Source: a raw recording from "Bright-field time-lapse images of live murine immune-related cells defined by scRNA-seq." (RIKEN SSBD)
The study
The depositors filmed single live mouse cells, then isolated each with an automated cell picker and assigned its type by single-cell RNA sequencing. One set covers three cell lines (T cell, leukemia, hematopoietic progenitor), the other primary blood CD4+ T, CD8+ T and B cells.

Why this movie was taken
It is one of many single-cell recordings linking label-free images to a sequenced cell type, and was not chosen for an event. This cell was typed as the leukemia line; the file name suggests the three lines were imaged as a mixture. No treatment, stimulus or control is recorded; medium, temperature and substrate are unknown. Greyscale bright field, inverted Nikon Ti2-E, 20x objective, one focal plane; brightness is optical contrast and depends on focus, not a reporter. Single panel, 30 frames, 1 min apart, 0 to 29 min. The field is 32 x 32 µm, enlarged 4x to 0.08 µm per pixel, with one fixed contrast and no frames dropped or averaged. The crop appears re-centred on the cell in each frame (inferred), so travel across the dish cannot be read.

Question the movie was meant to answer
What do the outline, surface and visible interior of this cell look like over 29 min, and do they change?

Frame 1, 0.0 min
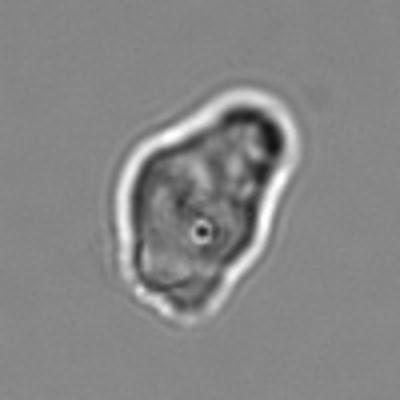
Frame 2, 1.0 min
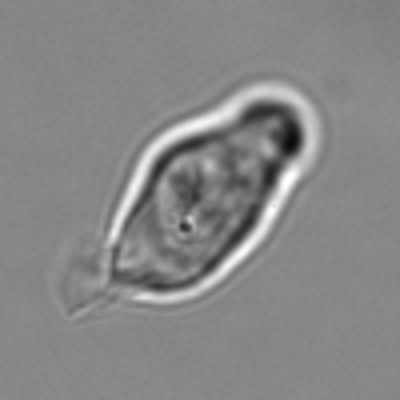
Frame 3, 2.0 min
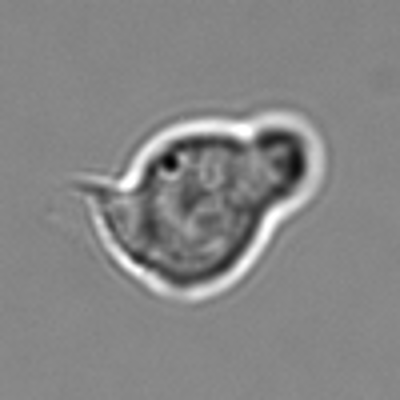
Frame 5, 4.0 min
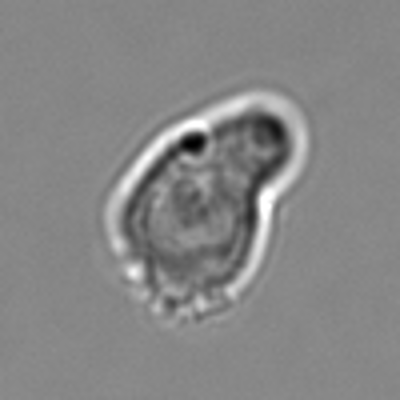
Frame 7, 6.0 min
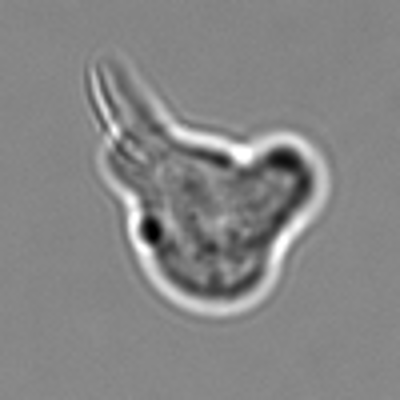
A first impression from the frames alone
The dense dot repeatedly drifts toward the knob, then jumps back toward the front, mostly when the cell stalls. Seen in frames: my rough contact-sheet estimates put the dot-to-patch distance near 10-12 µm in most frames. It falls to about 6 µm at 4, 9-10, 23 and possibly 15 min. The first approach is gradual (about 11, 10, 8, 6 µm from 1 to 4 min), but each return of about 3-5 µm takes one frame (4-5, 10-11, 15-16, 23-24 min), and there is a smaller one at 26-27 min. All these returns fall in stalls, recoils or rounding, and none in the bursts of travel. The notes describe single moves but not this repeating cycle. Established knowledge: polarised amoeboid cells can carry material rearward by cortical flow, with a forward return through the cytoplasm. Inference: the dot may ride the cortex rearward and be pushed forward when rear contraction squeezes a stalled cell. Tilted rolling could give similar projected distances. The dot's identity is insecure at 9-10 and 12-16 min.

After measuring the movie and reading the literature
Dark speck wanders around a crawling leukemia cell
In one crawling mouse leukemia cell, a dark speck moves around the edge of the rounded main body, sometimes near the rear knob and sometimes near the front, but a repeated slow drift backward followed by a forward jump was not shown.

The limits come first. This is one cell, tracked by eye, and all five of its large distance jumps involve at least one frame where the dot is probable rather than secure. Identity, depth and force cannot be tested in unlabelled single-plane images.

A mouse leukemia cell crawls with a rounded main body and a rear knob. The first reader proposed that a dense dot drifts toward the knob, then snaps forward when the cell stalls. The raw distances hold: 9-12 µm in 20 of 25 graded frames, with approaches to 6.3-7.4 µm at 4, 9-10 and 23 min and one-minute returns of 3.4-4.9 µm. The approach at 15 min is insecure.

Travel, thought unreadable in this re-centred crop, was recovered from the faint background, with 28 of 28 consistency checks exact. The named returns do fall at backward or almost zero motion, and the dot itself advanced over the dish in five of five.

The cycle is not shown. One of three approaches is gradual; two contain rearward jumps of 4.0 and 4.6 µm, also while the cell moves backward. Overall step asymmetry matches reordered positions (p = 0.24), and distance change does not follow forward motion (p = 0.82). In the first reader's favour, dropping the weakest frames restores an apparent asymmetry (skew 1.17). That part is undecided, not refuted.

A simpler geometry fits better. Twenty-one of 25 positions lie on a 4.6 µm circle with 0.34 µm scatter. A round outline does not simply force this: none of 500 random sets at the same edge depth was as tight. Swings of 66-84 degrees hardly alter the distance. I infer movement in the thin cytoplasm around the nucleus. A texture-matching test recovered artificial rotations in four of four controls; in three of four informative steps the dot moved 31-46 degrees while the interior turned 6-12. This favours motion of the dot over in-plane turning there; 18 steps say nothing, and tilting out of plane could still produce near and far positions by projection.

Of five other movies, none showed a trackable cycle by eye; two were not testable. Labelled lysosomes are known at the periphery, rear and body of migrating dendritic cells (PMC8184920). No paper for the dataset was found.

What remains is a hint: five of five jumps above 2 µm fall in backward steps, against ten of 22 overall. It comes from three episodes, was selected afterwards and vanishes at smaller cut-offs. Ordinary organelle motion is the best verdict.

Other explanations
1. Cortical-flow conveyor with contraction-driven forward return (first reader), about 15%. For: the dot advances over the dish in 5 of 5 named returns, the cell moving backward in four; the 1-4 min approach is gradual; step asymmetry appears (skew 1.17) if the weakest frames are dropped. Against: with all A/B frames no asymmetry (p = 0.24), and fast rearward jumps in backward steps too. Untested: actin, myosin, z.
2. Rotation of cell body or nucleus carrying a fixed body, about 10% as main cause. For: large swings, depth-like changes. Against: long-axis rolling alone cannot change axial position from 5.2 to 12.0 µm; texture turned much less than the dot in 3 of 4 informative steps. Out-of-plane oblique rotation not excluded.
3. Different bodies exchanged between frames, about 10% as main cause. For: all five jumps >3 µm use a B frame; the bright dot at 23 min is matched by exclusion. Against: no frame shows two equally clear main-body dots.
4. Display or measurement. Single-plane projection could by itself create apparent near positions. Re-centring cannot change dot-to-patch distance; registration removes it from travel. No frames were dropped or averaged. Recoil helps at 4-5 min only in part.
5. Reference patch moving in the knob: adds error; length-scaled and axial measures agree but share the same patch.

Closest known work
Nearest opened: PMC8184920 (passages). Lysosomes in dendritic cells migrating in collagen, filmed at 1 min intervals; perinuclear in unpolarised cells, peripheral and at the uropod in polarised ones, in body and rear during contraction. Same: leukocyte organelles at periphery, rear and body. Differs: labelled populations, no single dot followed against stall steps. Left as new: only a track of one unidentified dot in one cell.
PMC13503823 (opened, passages): endo-lysosomes gather at the uropod of migrating T cells; CCL19-containing vesicles kept position for up to five minutes. Same: amoeboid cell, rear organelles. Differs: stable rear position, labelled.
PMC4328143 (opened, passages): retrograde cortical flow in stable-bleb zebrafish cells. Same: the proposed rearward carrier exists elsewhere. Differs: cell type; passages read show no stall-linked granule return.
PMC9179490 (abstract only): centrosome usually behind the nucleus in migrating Dictyostelium.
PMC11094012 (abstract only): review of organelle positioning in motile cells.

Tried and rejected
Automatic dark peaks alone: confused by the rim and blind to the bright dot at 23 min. First script gave no output, repeated. Asymmetry by shuffle, jitter and rank test: no support, but sensitive to removing B frames. Distance change against forward motion (p = 0.82) and speed (p = 0.51): none. Distance change fell with larger turns of the cell axis (rho -0.57, p = 0.006), but that axis uses the same patch, it is one of several tests, and total dot step did not follow turning (p = 0.27). Texture rotation: 18 of 22 steps uninformative. Could not be run: z, organelle identity, actomyosin perturbation. Not done: blinded repeat placement and tracking in sister cells.

